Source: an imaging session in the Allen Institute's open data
# A thin sheet of neurons in mouse visual cortex marks the end of each picture

When a picture vanishes from the screen, one narrow level of this mouse's primary visual cortex answers more strongly and for longer than the rest. At 196 µm below the surface, about one neuron in six gives a large, brisk response roughly a tenth of a second after the picture is gone. About 40 µm higher, one in thirty does so. About 40 µm lower, one in fifty does, and the commoner response there is to fall quiet.

These offset cells behave as a group in other ways too. Most respond to the end of most pictures. They fluctuate together when the screen is blank. And when the picture changes, the event that earns the mouse water and excites a third of the local population, they respond less than usual. All this comes from one patch of cortex on one day, so the sheet still needs to be found in a second animal.

## The circuit and the experiment

Primary visual cortex receives the eye's signals through the thalamus, mainly in layer 4, and reworks them in layers 2/3 above and layer 5 below. Excitatory neurons make up most of each layer, with several kinds of inhibitory neuron scattered among them. In this seven-month-old female, neurons of all kinds carried a fast calcium indicator, jGCaMP8s, concentrated in the cell body. The recording therefore samples the whole local population, but cannot say which cells are inhibitory.

A two-photon microscope followed 3,173 neurons at eight depths, from 54 to 308 µm, in a column 400 µm wide, about eleven times a second. Activity is given as the percentage change in a cell's fluorescence, and differences in activity as points on that scale. By nominal depth most of the column is layer 2/3. However, cell bodies become larger and fewer below 232 µm, as they do on passing from layer 4 into layer 5, so the true layers may be deeper than the numbers suggest.

The mouse was at a late stage of training on a change detection task. For an hour, one of eight natural pictures flashed for 250 ms, followed by 500 ms of grey. The same picture repeated, typically 29 times, and licking when it changed earned water. There were 118 changes, and 160 flashes were left out without warning. Five minutes of grey came before and after the task, and a short film closed the session. The mouse ran for about two thirds of the task. It was an impulsive performer, cutting short 89% of trials by licking early.

## Offset cells crowd into one depth

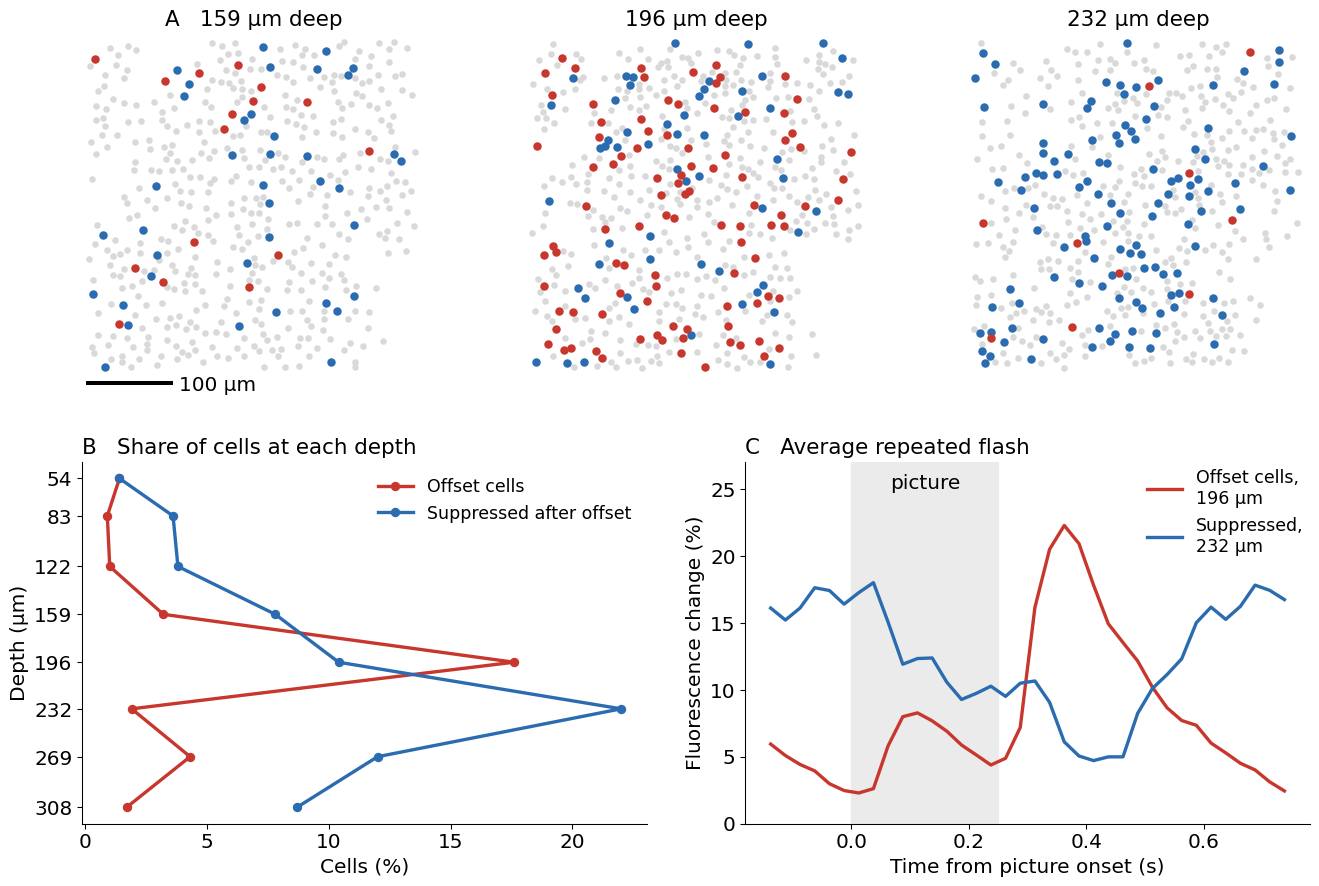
Every depth gave some answer to the end of a picture. Average activity peaked 60 to 90 ms afterwards, rising by 4.3 points at 196 µm and by 1.5 to 3 points elsewhere. At the other depths this peak quickly gave way to a dip. What set 196 µm apart was the number of cells with a large response that outlasted it.

An offset cell is here one whose activity, 100 to 180 ms after a repeated picture ends, reliably stands at least five points above its level both before the picture and late in the picture. Of 153 such cells, 97 lay at 196 µm. They made up 17.6% of the neurons there, against 3.2% at 159 µm, 1.9% at 232 µm and at most 4.3% anywhere else. They were spread across the whole field without clear clumps. The sheet thus spans the 400 µm field and is thinner than the 70 to 90 µm between the two flanking depths.

The sheet's cells began to rise about 45 ms after the picture ended and peaked at about 105 ms. As a group they also gave a response to picture onset, about a third as large, with the same delay to its peak. Each edge of the flash seems to trigger its own response: when the display happened to end a picture 17 ms early or late, the second response came about 10 ms earlier or 18 ms later. The offset response was dependable, lifting the group above its baseline on 98% of repeats. It was also general: the typical cell marked the end of six of the eight pictures, but the start of only two. When a picture was omitted, no response came at the time it would have ended.

Running and licking do not explain the sheet. Offset cells made up 17.5% of that depth when the mouse stood still, 16.4% when it ran and 17.1% when it was not licking. The sheet was as sharp before correction for background fluorescence as after, and its cells were no noisier than their neighbours. It was missing at 159 µm, which was scanned at the very same instants.

One level down, the pattern reversed. At 232 µm, 22% of cells were more than five points below their pre-picture level at the moment the sheet was excited. These cells were most active in the grey gap, dropped when the picture appeared and dropped again when it left; fewer than a tenth of cells at that depth lost five points in the second drop alone. This lower band is less distinct than the sheet, and its share rose to about a third late in the task or when the mouse stood still. Measured against each cell's own variability, suppression was about as common at 269 µm (12%) as at 232 µm (13%).

Recordings from other mice in this task have found cells with a brief onset response and sometimes a smaller offset response (Nitzan and Buzsáki, 2025). Here the offset dominates, and the cells share a depth. The short delay suggests fairly direct visual drive. My guess is that a thalamic pathway signalling brief changes ends in a narrow stratum, perhaps near the top of layer 4, and also recruits inhibition onto the cells beneath. Stray light from the screen dipped during all eight pictures, so the cells could simply be responding to a brightening as grey returns. Mouse visual cortex is known to group cells into patches by preference for light and dark (Tring and colleagues, 2022). Pictures brighter than the grey would test this.

## One depth differs in timing, while sideways position weakly sorts pictures

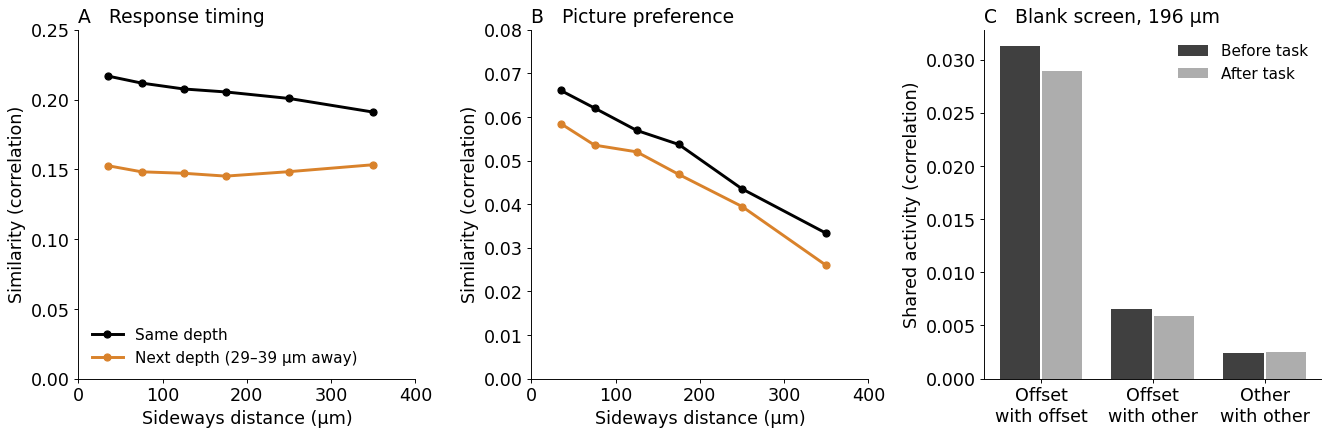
Two cells at the same depth, 300 to 400 µm apart, had more similar response time courses (correlation 0.19) than two cells almost on top of each other at adjacent depths (0.15). Preference among the eight pictures followed the opposite rule. It was only faintly shared, but the resemblance halved with sideways distance, from 0.066 within 50 µm to 0.033 at 300 to 400 µm. A step to the next depth barely reduced it (0.058).

The timing effect comes mainly from the two middle depths. With 196 and 232 µm set aside, distant cells at one depth and close cells at adjacent depths were equally alike (0.21). Cells at 159 and 232 µm resembled each other (0.17) more than either resembled the cells between them (0.12 and 0.07). The sheet's depth is therefore one odd level within an otherwise fairly uniform column. The sideways decline in picture preference is what the map of visual space would produce, because cells stacked vertically view the same part of each picture.

The middle depths differed in other ways. Running raised activity during the pictures by 5.2 points at 232 µm, 3.4 at 196 µm and 2 to 3 at the two deepest levels, but by less than one point in the top three depths. Among depths with enough cells to compare, picture identity was poorest at 232 µm: 300 cells there identified a single flash 82% of the time, against 97% at 83 µm and at least 99% at the two deepest levels. Reliable responses to the film, by contrast, grew steadily more common with depth, from 34% of cells at the top to 94% at the bottom. That agrees with the known rise in visual responsiveness with depth (O'Herron and colleagues, 2020).

## The sheet holds together on a blank screen

In the five minutes before any picture had appeared, the future offset cells were already fluctuating together (panel C above). With running and the column's overall activity discounted, their average pairwise correlation was 0.031, against about 0.002 among other cells at that depth. After the task it was 0.029. These correlations are small, but no random group of the same size from that depth exceeded 0.012. They persisted between offset cells more than 200 µm apart, at about 0.025, so light spilling between neighbours cannot account for them.

Across all pairs in the column, similarity of flash responses hardly predicted shared activity on grey (correlation 0.05). Other strongly responding groups did hold together, however. Cells at the same depth that answered picture onset were about half as correlated as the offset cells, and the ramp cells described below about twice as correlated (0.07).

Offset cells also had their own relation to running. On the grey screen after the task, their activity halved when the mouse ran, from 8.8% to 4.2%, while their neighbours' average barely moved. That fall was confined to those five minutes: during the task and the film, running did not lower their activity, but raised it much less than their neighbours'. Their response to a vanishing picture was nearly the same in both states, 13 points when still and 14 when running.

Cells that share a stimulus response and spontaneous fluctuations probably share an input or connect to one another. That day's task did not create the grouping, although earlier training might have.

## A second group climbs whenever the screen stays empty

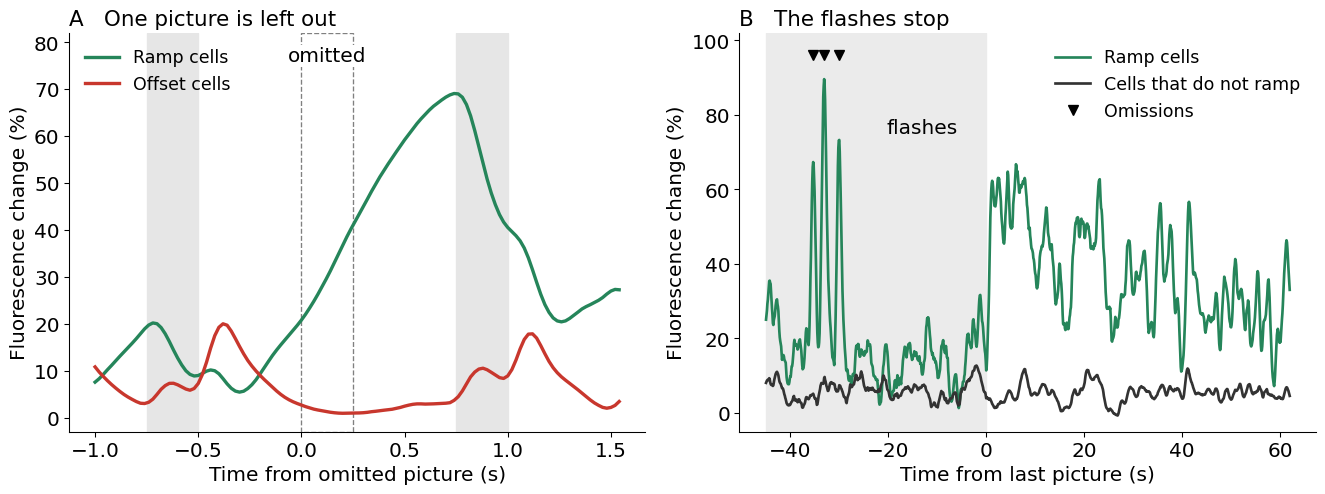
When a flash was omitted, 14% of all cells rose by more than ten points. The strongest 84, or 2.6% of the population, rose by more than thirty; I call these ramp cells. All but seven lay at 232 µm or above. They climbed from about 5% to 70% over a second, until the next picture cut them off. As a group they rose on every one of the 160 omissions, whichever picture was missing and whether or not the mouse was running.

Three observations argue against reading this as surprise. First, the climb began about 200 ms after the previous picture ended, some 300 ms before the next was due, and passed through the due time without a jump. Second, when the task finished, the cells stayed high long after any single flash could have been expected. With the mouse running throughout, they averaged 55% from 3 to 10 seconds after the last picture and 39% from 10 to 30 seconds, against 20% in the final minute of flashes. Third, with the mouse standing still, they were twice as active on the grey screen before the task as during the task (16% against 8%).

The simplest account is that these cells are active on a blank screen and each picture knocks them down. An omission gives them time to recover. A rebound or expectation may add something, since their peak in an omission was twice their settled level on grey, even during running. Nitzan and Buzsáki (2025) likewise found that cortical firing ramps through an omission without interruption.

Inhibitory neurons that express the peptide VIP are known to ramp in this way when pictures are familiar (Garrett and colleagues, 2020), and to be active during running (Millman and colleagues, 2020). The ramp cells fit that description, rising from 19% to 34% when the mouse ran on grey, the opposite of the offset cells. Some are probably VIP cells, but nothing here identifies them. The wider 14% is too numerous to be VIP cells alone.

## A changed picture excites the column but weakens the offset response

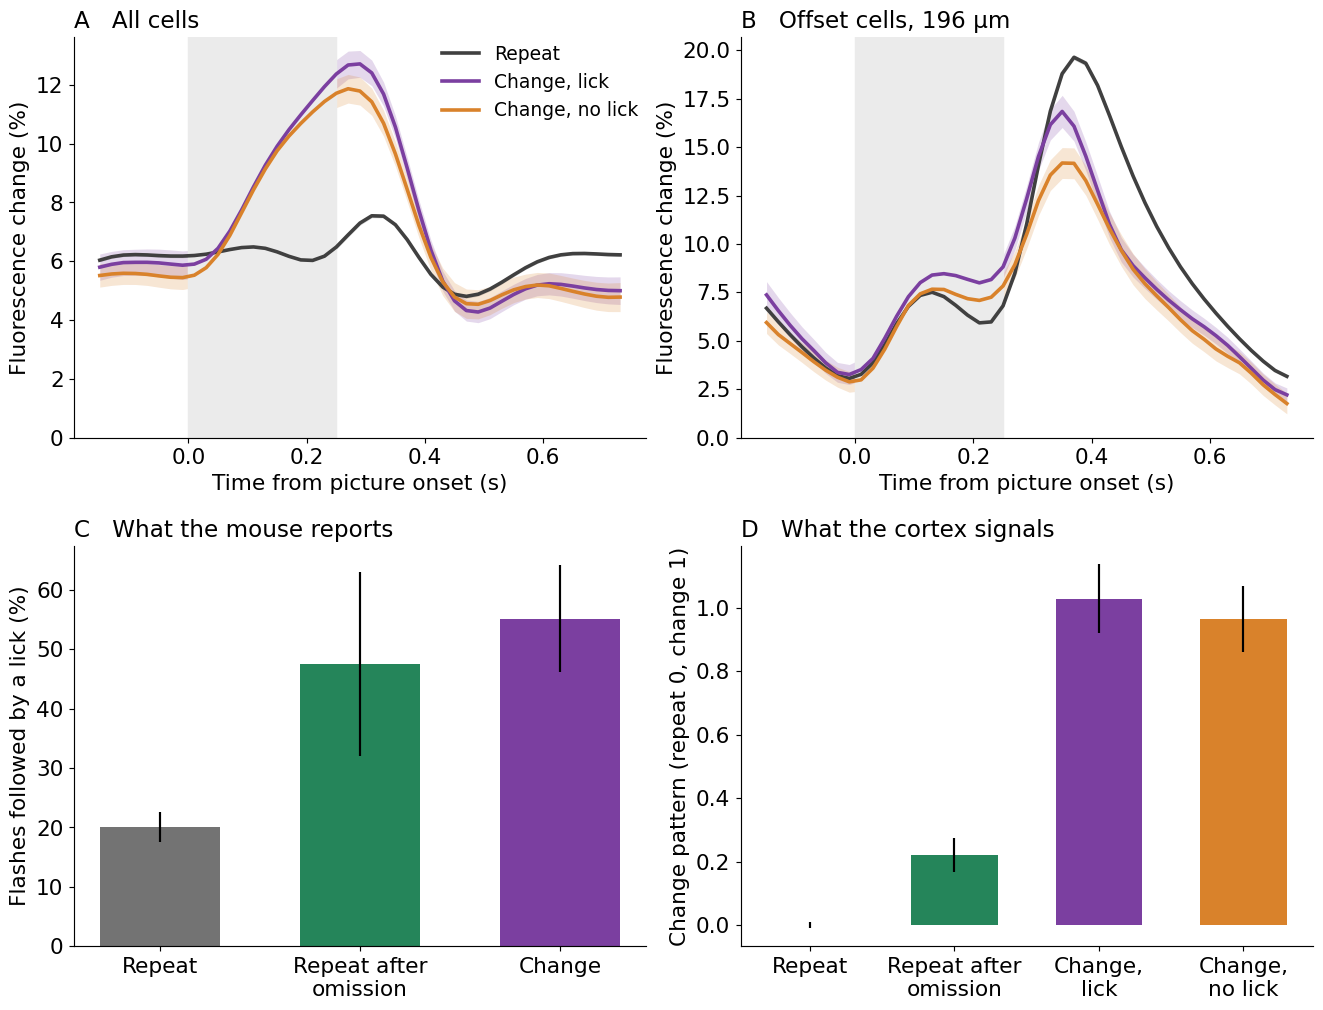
A repeated picture hardly changed the column's total activity while it was on the screen. Some cells rose and others fell, leaving an average gain of 0.4 points. A changed picture raised the average by 4.6 points (panel A). Thirty-four percent of cells responded reliably more to a change than to a repeat, and only 1% responded less. The surge lasted one flash: on the second showing the average gain was back to 0.6 points.

The repeated picture was nevertheless still represented. The differences in activity that tell the eight pictures apart kept about 70% of their size, though the part freshly evoked by each flash fell to just under half. The whole population still identified a repeated picture more than 99% of the time. Repetition removes the net excess of activity and leaves a weaker but easily read signature of the picture.

The sheet went against the column (panel B). Its offset response after a changed picture began normally but ended sooner, measuring 8.7 points against 13.5 after a repeat. That is a loss of about a third in cells picked for their response to repeats, and about a fifth in cells picked on both kinds of flash. By the next flash the response had recovered to 12.1. The loss occurred whether or not the mouse licked, and also when its running speed held steady. The sheet's depth also had the fewest cells that favoured changes, 19%, against 31 to 51% elsewhere.

The surge probably arises because a changed picture uses synapses that repetition has not yet weakened, a mechanism that reproduces neural responses in models of this task (Hu and colleagues, 2021). A tempting explanation for the shortened offset response is inhibition trailing that surge. The size of the surge did not consistently predict the size of the offset response, however, and the cause remains open.

## The mouse misses changes that its cortex registers

At moments when it had not licked for three seconds, the mouse licked after 55% of changes and 20% of ordinary repeats (panel C). Its cortex did much better. The surge was the same on the 64 changes that drew a lick as on the 54 that did not, 4.7 against 4.6 points. The pattern of activity ranked a missed change above an ordinary repeat 97% of the time. The misses, 19 of which fell in one four-minute lull in licking, therefore probably arose beyond this patch of cortex, in the decision to act.

The mouse also made a telling error. It seldom licked at an omission (3 of 34 occasions), but it licked at 48% of the unchanged pictures that followed one (19 of 40), nearly as often as at real changes. Other mice do this too, and a model in which synapses recover during the longer gap reproduces it (Hu and colleagues, 2021).

In this column, however, the response to the returning picture only faintly resembled a change. On a scale where the pattern evoked by a repeat is 0 and that evoked by a change is 1, it scored 0.22 (panel D), and it raised average activity by just 1.5 points. Total fluorescence did reach 10.1%, against 10.3% for a change and 6.5% for a repeat, but mostly because ramping cells were still elevated when the picture came back. Fluorescence outlasts firing, and the estimated firing rose less than half as far above a repeat as it did for a change. Leftover ramp activity might help to tip the mouse into licking. This is a guess, and a weak one, because flash-to-flash differences in the total scarcely predicted licking.

## What this column does

Within a third of a millimetre of depth, partly separate groups of neurons report which picture is present, that it has changed, that it has just ended, and that the screen has stayed empty. The reports of change and emptiness are known from other mice. What this session adds is that the strongest reports of an ending can be concentrated in a thin sheet of cells, which share activity even with nothing to see. Had the depths been pooled, those cells would have been a scattered 5% of the population.

